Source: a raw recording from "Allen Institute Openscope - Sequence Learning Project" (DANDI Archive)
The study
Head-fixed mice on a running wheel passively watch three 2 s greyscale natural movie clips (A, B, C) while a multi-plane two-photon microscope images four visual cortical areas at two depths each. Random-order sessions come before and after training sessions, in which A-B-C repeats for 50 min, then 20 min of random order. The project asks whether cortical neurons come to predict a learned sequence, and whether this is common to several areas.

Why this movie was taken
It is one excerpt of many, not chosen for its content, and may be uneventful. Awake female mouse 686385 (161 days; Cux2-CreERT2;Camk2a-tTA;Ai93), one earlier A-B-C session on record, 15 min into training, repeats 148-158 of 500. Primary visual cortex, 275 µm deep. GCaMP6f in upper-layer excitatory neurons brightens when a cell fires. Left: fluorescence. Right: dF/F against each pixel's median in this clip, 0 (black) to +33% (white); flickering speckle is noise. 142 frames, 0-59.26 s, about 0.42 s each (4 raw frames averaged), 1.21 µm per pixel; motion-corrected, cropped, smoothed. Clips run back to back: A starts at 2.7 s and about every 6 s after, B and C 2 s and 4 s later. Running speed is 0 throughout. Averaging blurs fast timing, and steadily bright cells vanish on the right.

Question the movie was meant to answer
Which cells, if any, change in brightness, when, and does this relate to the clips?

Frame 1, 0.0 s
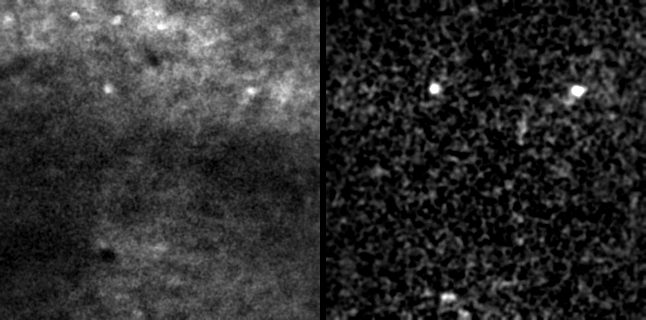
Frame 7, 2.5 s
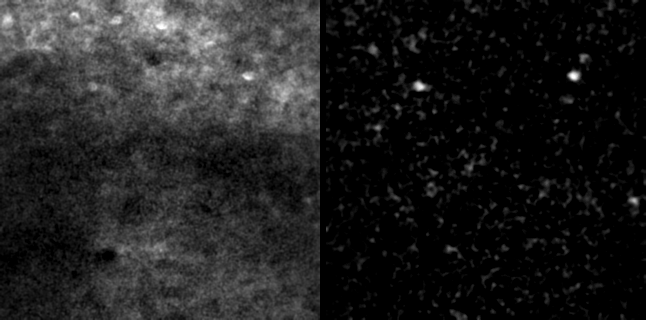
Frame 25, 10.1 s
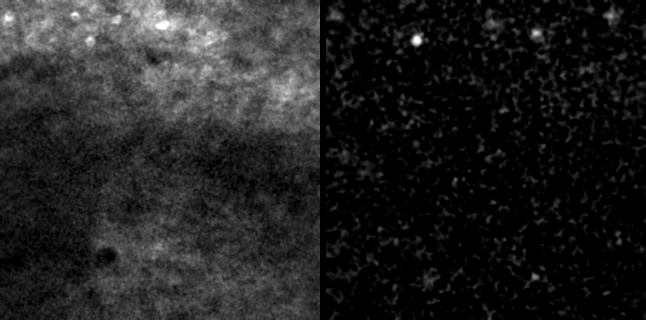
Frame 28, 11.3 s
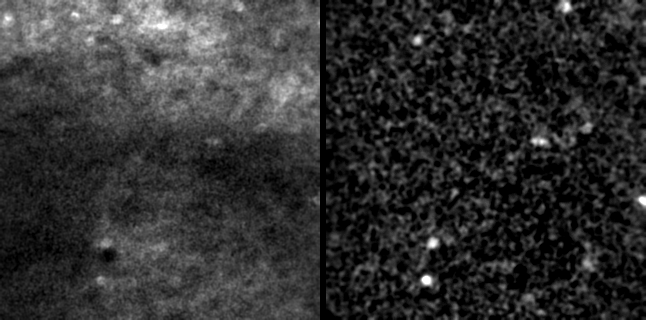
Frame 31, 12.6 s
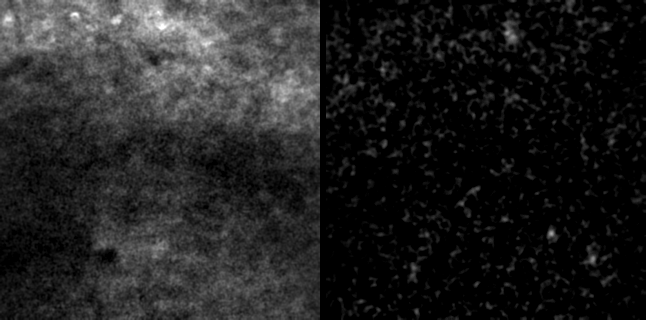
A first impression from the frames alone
Two distant sequence-locked neurons respond and skip in the same repeats, in bouts. By the notes, the boundary neuron fires at the A-to-B changes near 4.7, 10.7, 28.7, 34.7 and 58.7 s and skips those near 16.7, 22.7, 40.7, 46.7 and 52.7 s. The lower-edge B neuron fires within B at 0.0, 5.9-6.3, 30.3 and 35.3-35.7 s. In the nine B clips where both can be scored, they agree in eight. The exception is the B near 10.7 s, which the lower-edge cell skips, though a diffuse focus at about its site glows at 13.4 s, early in C. One C neuron at the dim-zone edge (1.7, 13.4, 37.4 s) also falls in these stretches. Inference: responsiveness may come in bouts (about 0-13 s, 29-38 s, again at 58 s) in a mouse that never runs, as a slow arousal or gaze fluctuation could produce. The pattern was found post hoc in few repeats and may be chance.

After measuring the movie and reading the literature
Two distant cells' shared skips may be chance
Two well-separated mouse visual-cortex neurons respond at fixed points of a repeating film and were strong or weak together on 8 of 9 repeats, but this is only borderline once one allows for choosing the pair afterwards, and the other film-locked cells do not join in.

Untested first. The tests that would settle this, correlation over all 500 repeats and comparison with pupil and gaze, cannot be run on this excerpt. Any cause is therefore inference.

What is seen. A neuron in the bright upper tissue flashes by 23-39% near the A-to-B change in 5 of 10 repeats. A second neuron 323 µm away brightens within B in 4 of 10. In the nine B clips where both can be scored they agree in 8, or 7 with a stricter threshold. The spots are compact and do not follow motion.

Two corrections. In 5 of 5 weak repeats the boundary neuron still rises slightly at B onset, mean 4.3%, so it is graded rather than skipping; averaging and noise hide this. And the C neuron offered as a third member has 1 of its 4 events in a supposed silent stretch.

Is the coincidence more than chance? Borderline. Alone, the pair gives p = 0.048 for agreement and 0.022 for amplitude. Allowing for choice among 28 pairs, p is 0.52 for agreement, and for the strongest amplitude correlation (r = 0.87) mostly 0.05-0.09, rising to 0.30-0.47 when large responses are clipped harder. Against my reading, a late-A neuron varies oppositely to the boundary neuron (r = -0.77), and the most negative pair beats shuffles (p = 0.002-0.033), so repeats may not be independent across cells.

Is it a field-wide bout? Not supported. The other six locked sites respond as often when the boundary neuron is on as off (0.46 vs 0.47), and their mean correlation is slightly negative. Of 18 other sites with at least three hits, 7 correlate positively with the boundary neuron and 5 with the lower one. A simulated strong common gain would usually have been found, but halving of gain only 43% of the time. Field activity does fall late in the clip, a possible state change, yet within the first six cycles it is equal on and off.

Other movies. The pair repeats in 0 of 1 testable movie: the lower neuron is silent three days later. Positive sharing is absent in 2 of 2 other testable movies. A spot near the boundary site fired on three consecutive B onsets on day 164, but may be another cell.

Known work. The record reports nothing on this; no paper was found. Sparse, timed film responses with largely stochastic within-session amplitude are known in mouse V1 (PMC8397750), as are shared gain (PMC4534383) and pupil-linked changes (PMC9481246).

Conclusion (inference): chance coincidence of two ordinary variable neurons, about 70%; a gain shared by a few cells, about 20%.

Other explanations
1. Gain shared by a small subset including these two cells (common input, or gaze affecting their receptive fields alike): about 20%. For: r = 0.70-0.87, corrected p mostly 0.05-0.09, graded boundary responses, and the anticorrelated late-A cell. Against: two cells, 9 repeats, threshold- and clipping-dependent; lower cell silent on day 164.

2. A slow state (arousal or gaze) gating the whole field in bouts: about 8%. For: events above 6 SD per frame fall from 0.6-2.3 to 0.4-0.6 late in the clip. Against: in the first six cycles activity is equal on boundary-on and -off repeats (1.41 vs 1.40); over nine, exact p = 0.13; the late-A cell fires at 22.3, 46.2 and 52.1 s, just before three weak boundary repeats; the boundary cell fires fully at 58.8 s. Limit: the sharing test detects a shared gain of 0 in 100%, 0.3 in 87% but 0.5 in only 43% of simulations, so mild gating is not excluded.

3. Motion, focus, projection or averaging artefact: about 2%. Averaging 4 raw frames and smoothing blur timing and can hide weak responses, making graded ones look like skips (seen for the boundary cell); they cannot create two spots 323 µm apart on chosen repeats. Median-based dF/F is not the cause, since the events are in the fluorescence panel. A small z-shift is not excluded. Excerpting matters most: 9 of 500 repeats is what makes coincidence easy.

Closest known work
Nearest: PMC8397750 (opened, passages). Mouse V1 L2/3, repeated natural movies: sparse, precisely timed episodes, responses varying 'in a largely stochastic manner' across trials within a session. Same: fixed timing, variable amplitude. Differs: 30 s clip, many cells, weeks. Left as new: only the two-cell coincidence, which is unproven.

PMC4534383 (opened, passages): trial variability in V1 populations largely shared, as multiplicative gain plus additive offset. Same: the idea proposed by the first reader. Differs: includes anaesthetised cat, larger populations; our locked cells show no common positive gain.

PMC9481246 (opened, passages): Allen Neuropixels, similarity of responses to repeated movies depends on pupil and running. Differs: population vectors, pupil measured.

PMC4040453 (opened, passages): response reliability and noise correlations in two-photon mouse V1, studied with direction tuning.

PMC8397766, PMC10619982, PMC8853659: search abstracts only, not opened.

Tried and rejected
Whole-field bouts as a strong effect: not supported.

Motion as cause: not supported.

True failures in the boundary cell: rejected, 5 of 5 weak repeats keep a small response.

Boundary cell on other days:
- Day 164: a spot at about 110,19 fires strongly at three consecutive B onsets (10.8, 16.8, 22.8 s) of ten, which looks like clustering, but it is displaced about 6 px (8 µm) relative to a steady bright neighbour, so it may be another cell. The mapped site itself shows small B-onset rises (mean 0.053 vs 0.005 ± 0.009), partly spill from that spot.
- Day 167, random order: the mapped site brightens clearly at 2 of 8 Bs (4.7, 14.8 s), weakly at 10.8 s, not at the last four, and strongly at 32-37 s in A and grey, so it is not purely B-driven there.

These single-site clusters are in favour of slow variation in one cell, but say nothing about the pair.

